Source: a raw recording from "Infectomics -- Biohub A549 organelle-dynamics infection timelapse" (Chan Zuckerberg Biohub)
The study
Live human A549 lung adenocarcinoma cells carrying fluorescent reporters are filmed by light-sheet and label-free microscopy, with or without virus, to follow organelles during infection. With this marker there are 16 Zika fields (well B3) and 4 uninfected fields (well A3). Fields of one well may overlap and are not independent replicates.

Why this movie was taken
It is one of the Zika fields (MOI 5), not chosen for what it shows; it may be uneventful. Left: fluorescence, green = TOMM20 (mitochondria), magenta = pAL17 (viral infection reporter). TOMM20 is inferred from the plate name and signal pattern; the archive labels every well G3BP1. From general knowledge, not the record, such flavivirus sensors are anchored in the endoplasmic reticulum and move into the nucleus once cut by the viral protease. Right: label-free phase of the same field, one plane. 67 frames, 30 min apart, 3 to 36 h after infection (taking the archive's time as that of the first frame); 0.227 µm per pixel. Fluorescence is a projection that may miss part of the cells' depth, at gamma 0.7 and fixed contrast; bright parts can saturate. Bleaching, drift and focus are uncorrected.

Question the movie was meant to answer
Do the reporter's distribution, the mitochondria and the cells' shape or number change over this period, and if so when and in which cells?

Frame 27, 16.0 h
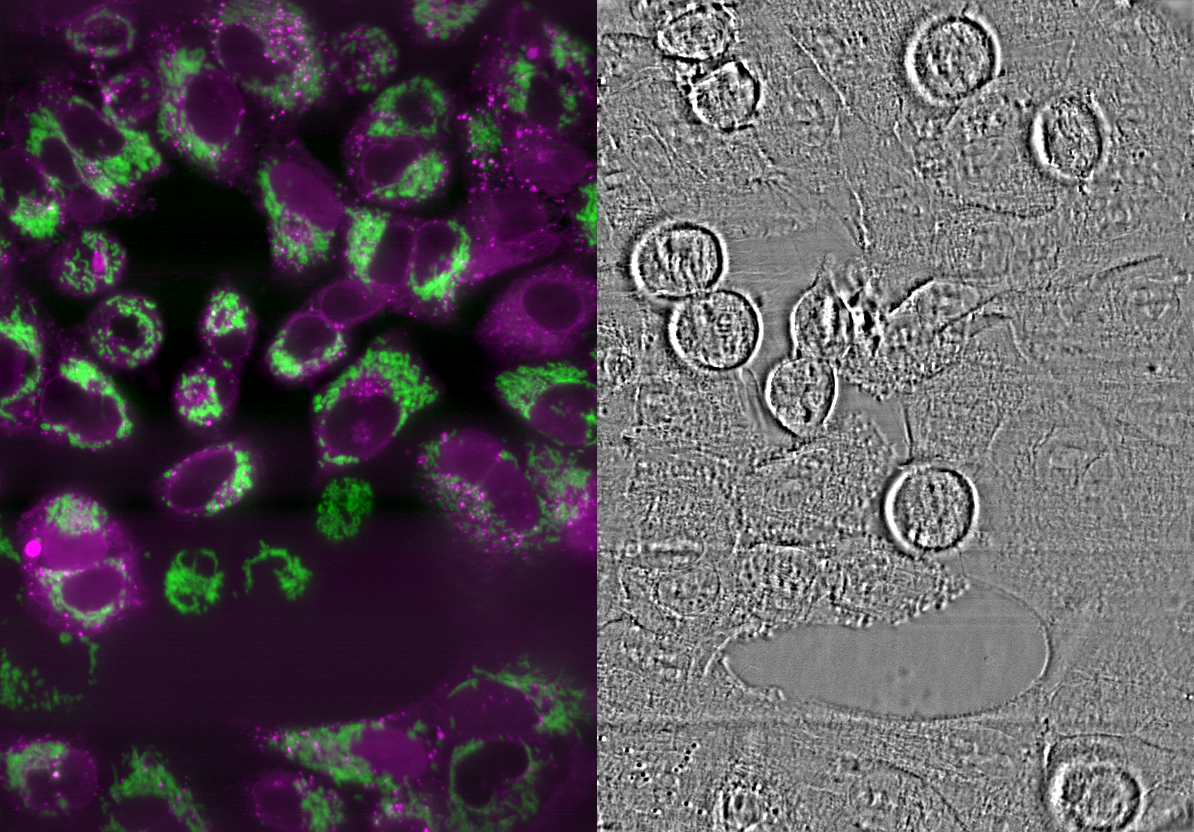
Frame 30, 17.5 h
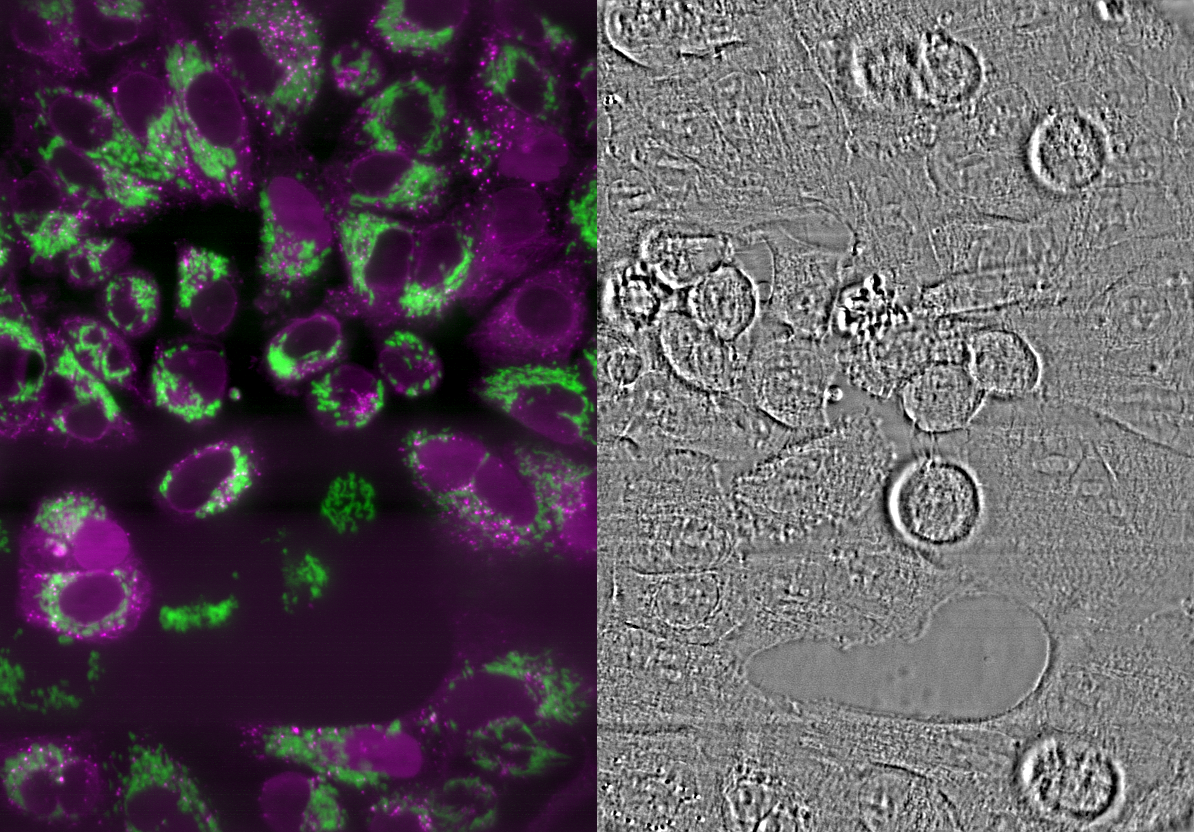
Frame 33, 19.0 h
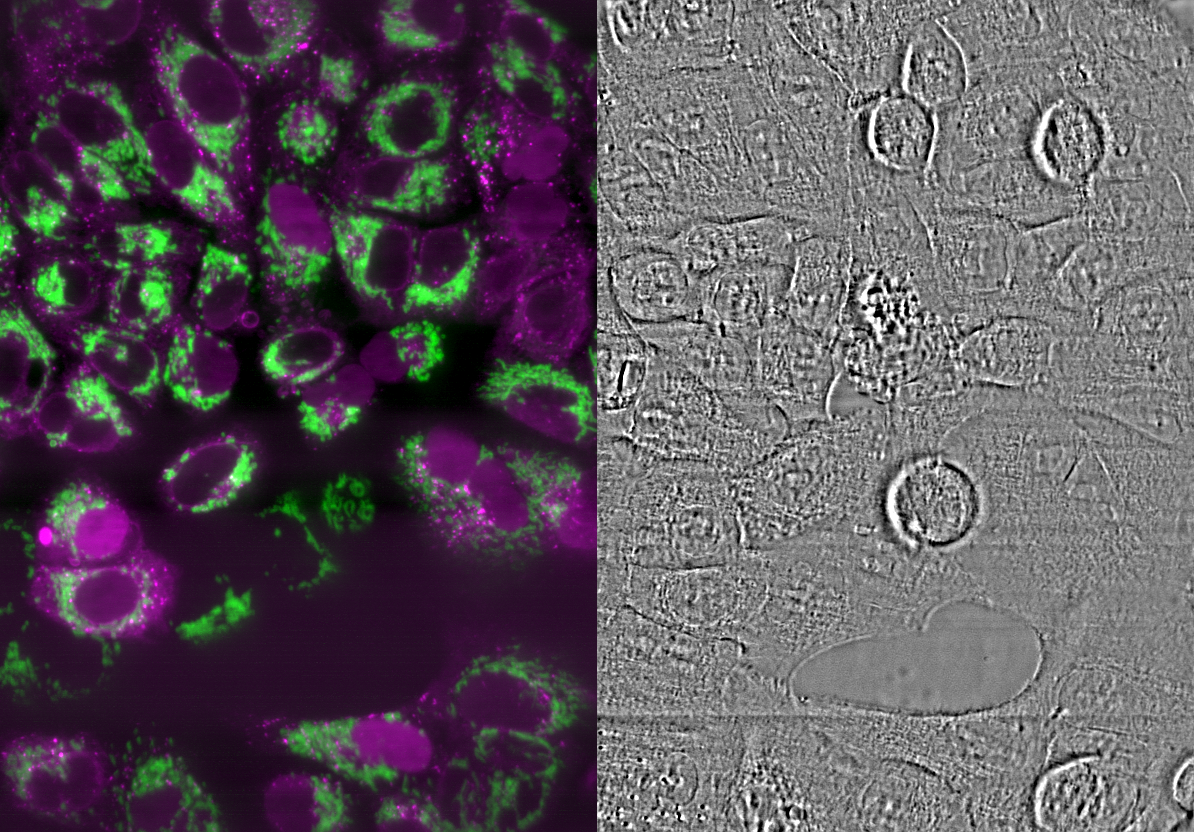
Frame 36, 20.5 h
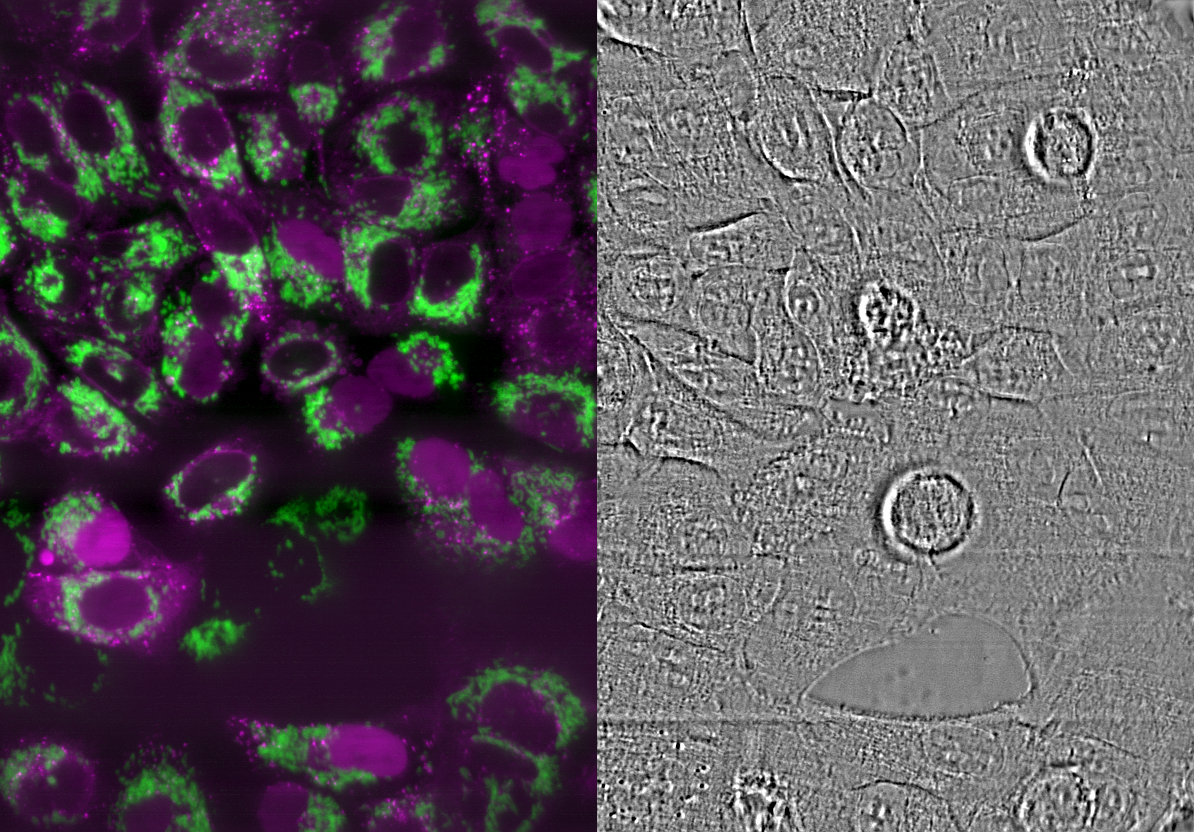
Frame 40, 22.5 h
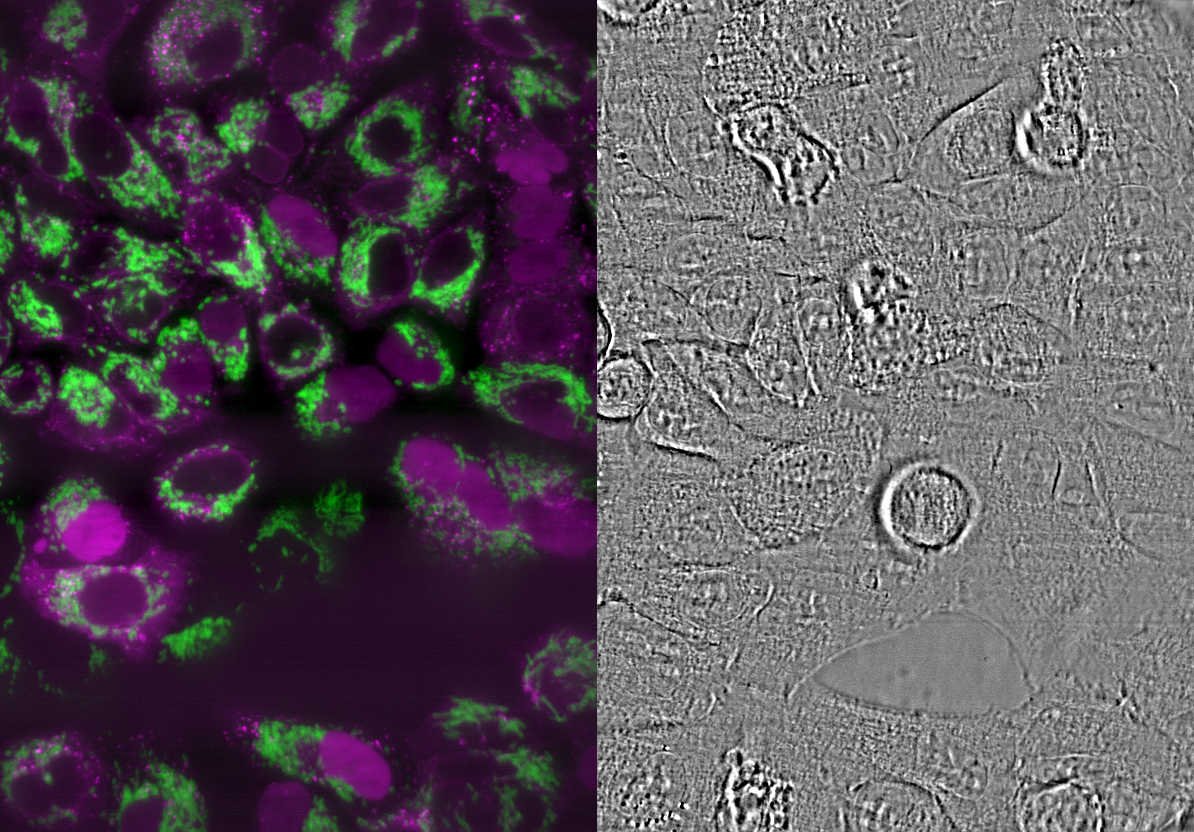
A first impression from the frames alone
Mitochondrial beading in filled cells seems to follow recent mitosis, not the amount of nuclear sensor. Seen: the four filled cells with the clearest sparse, rounded mitochondria and compact bodies (about 24-36 h) are daughters of the 15.5 h and 17 h divisions. The undivided cell above the smaller gap filled by about 15-17 h and the elongated cell has a much brighter nucleus, yet both keep networks. Dark-nucleus daughters to the left regained threads after their own divisions. Established: mitochondria fragment in mitosis and refuse afterwards, and Zika has been reported to alter mitochondrial dynamics. Inference: cells that carry infection through mitosis may fail to refuse mitochondria and re-spread. This would explain why the notes found no simple link between beading and sensor level. Only two lineages are involved, and they are neighbours beside a corpse, so a local effect is a serious rival.

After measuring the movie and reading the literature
Mitochondrial beading also occurs without recent division
In Zika-exposed cells whose nuclei filled with the infection reporter, mitochondria turned into beads in five of eight cells seen to divide but also, clearly, in one of five not seen to divide, while one divided cell kept long threads, so these few cells cannot show that division is the cause.

Cells exposed to Zika virus here carry a sensor that fills the nucleus once the viral protease is active, and a green mitochondrial marker. The first reader saw beaded mitochondria in four daughters of two recent divisions and proposed that cells carrying infection through mitosis fail to fuse their mitochondria again.

The pattern is partly there. The divisions occur at 15-15.5 h and 16.5-17.5 h. By eye, three of four filled daughters later hold sparse round mitochondria; the fourth is a clump. A filled neighbour that does not divide keeps threads. The fraction of round objects is 0.38-0.55 in the daughters and 0.28 in that neighbour, with overlapping intervals for two daughters. The elongated comparison cell is too blurred to help.

Evidence on the other side must come first. By a rule set afterwards, 5 of 8 filled cells that divided are beaded, against 1 of 5 not seen to divide. This leans towards the reader, but is small and includes sisters. The four daughters also show no measured recovery after division (0.40-0.52 at frames 29-38), though two look partly re-spread by eye. One daughter pair's mother had filled before dividing; the divisions traced elsewhere preceded filling, so that exact condition was not tested again.

What fails is the general claim. In another field of the same well, one cell followed in every frame without dividing goes from 0.21 to 0.50. Another divided near 6 h, filled, and still has long threads at 27-35 h, at 0.25. A pair in a third field divided near 7.5 h, had threads afterwards, and beaded about 15 h later. So a division within the movie is not necessary, division is not sufficient, and recovery can come first; each point rests on one or two cells. Two more undivided cells look granular, but the measure does not confirm them. Whether beading follows or precedes filling is unresolved.

The likeliest account is a late, uneven change in reporter-positive cells, with division at most a risk factor. That infection causes it is inferred: uninfected cells show ring-shaped mitochondria, and the excess change across Zika fields is small, one well per condition. Projection matters: in small compact cells threads may appear as dots, and depth may be cut off. Choosing clear frames and cells by hand could also have favoured either reading.

Zika-induced short rods and swollen puncta are published in neural and glioblastoma cells (PMC7785723), with similar reports in retinal and trophoblast cells. I found no paper testing division history. The record has no paper.

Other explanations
Division raises the chance of beading without being required: about 30%; the tally leans this way but is too small. Failure to refuse specifically when infection is already advanced at mitosis: about 15%; D3/D4's mother had a filled nucleus before dividing and the four main daughters show no measured recovery, whereas the divisions traced elsewhere came before filling, so this narrow version was not tested outside two neighbouring lineages. The general version, that post-mitotic cells that fill cannot regain networks, is contradicted by other4 R and the other2 pair. (These overlap, so the percentages do not sum to 100.) Cell shape and projection: about 25% as contributor; D1-D4 are small compact cells in which threads may be seen end-on or be merged, while U1 and other4 R are flatter. Culture age, imaging or TOMM20 overexpression: about 25% as contributor; uninfected unfilled cells show rings already at frame 1, although four such cells at frame 67 score only 0.21-0.36 on 14-23 objects each, and dim cells (other2 pair) bead too. Local effect of the corpse/blebbing neighbour in the main field: about 10%, not excluded for those four cells.

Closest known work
Nearest, PMC7785723 (opened at passages): Zika in neural stem cells and SNB-19 at 24 h, 'short rods and swollen puncta', fragmentation correlating with viral protein, lower MFN2. Same end state; differs in cell type, fixed cells, no lineages. PMC7381349 (opened at passages): fragmentation in Zika-infected RPE cells; cites dengue blocking fusion in A549 and elongation in Huh-7. PMC10539660 (opened at passages): round, shortened mitochondria from 4 h in JEG-3, via NS4A and Drp1. Not opened, abstracts only: PMC5180086 (mitotic abnormalities in Zika-infected neural progenitors), PMC5850402 (live Zika reporter), PMC12336820 (orthoflavivirus protease reporter). What is left as new: only a small, inconclusive comparison of beading with division history in live A549 cells; two searches found no paper testing this.

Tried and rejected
Hessian blobness: narrow range and no clear separation of cells (0.14-0.22); it scored other2 L high (0.199) at frame 19 when it looked networked. Automatic filled-nucleus mask counted 14-20 'filled' nuclei in controls at frame 2, so its near/far split is not used. Object length merged crowded mitochondria. Peak ratio and coherence: AUC 0.86-0.90, but in-sample on frames I labelled, and U1 scored 0.60 and 0.55 at frames 34 and 42. Aspect ratio is hand-placed, unblinded, and intervals resample objects only. It does not support the beading I see in other4 a (0.34 to 0.38; direction reverses at the lowest threshold, 0.47 to 0.31) or L2 (0.35 to 0.33), and L1 (0.25 to 0.41) has overlapping intervals. No lineage census of all 20 fields, no blinded scoring, no mitosis block; these are missing tests.

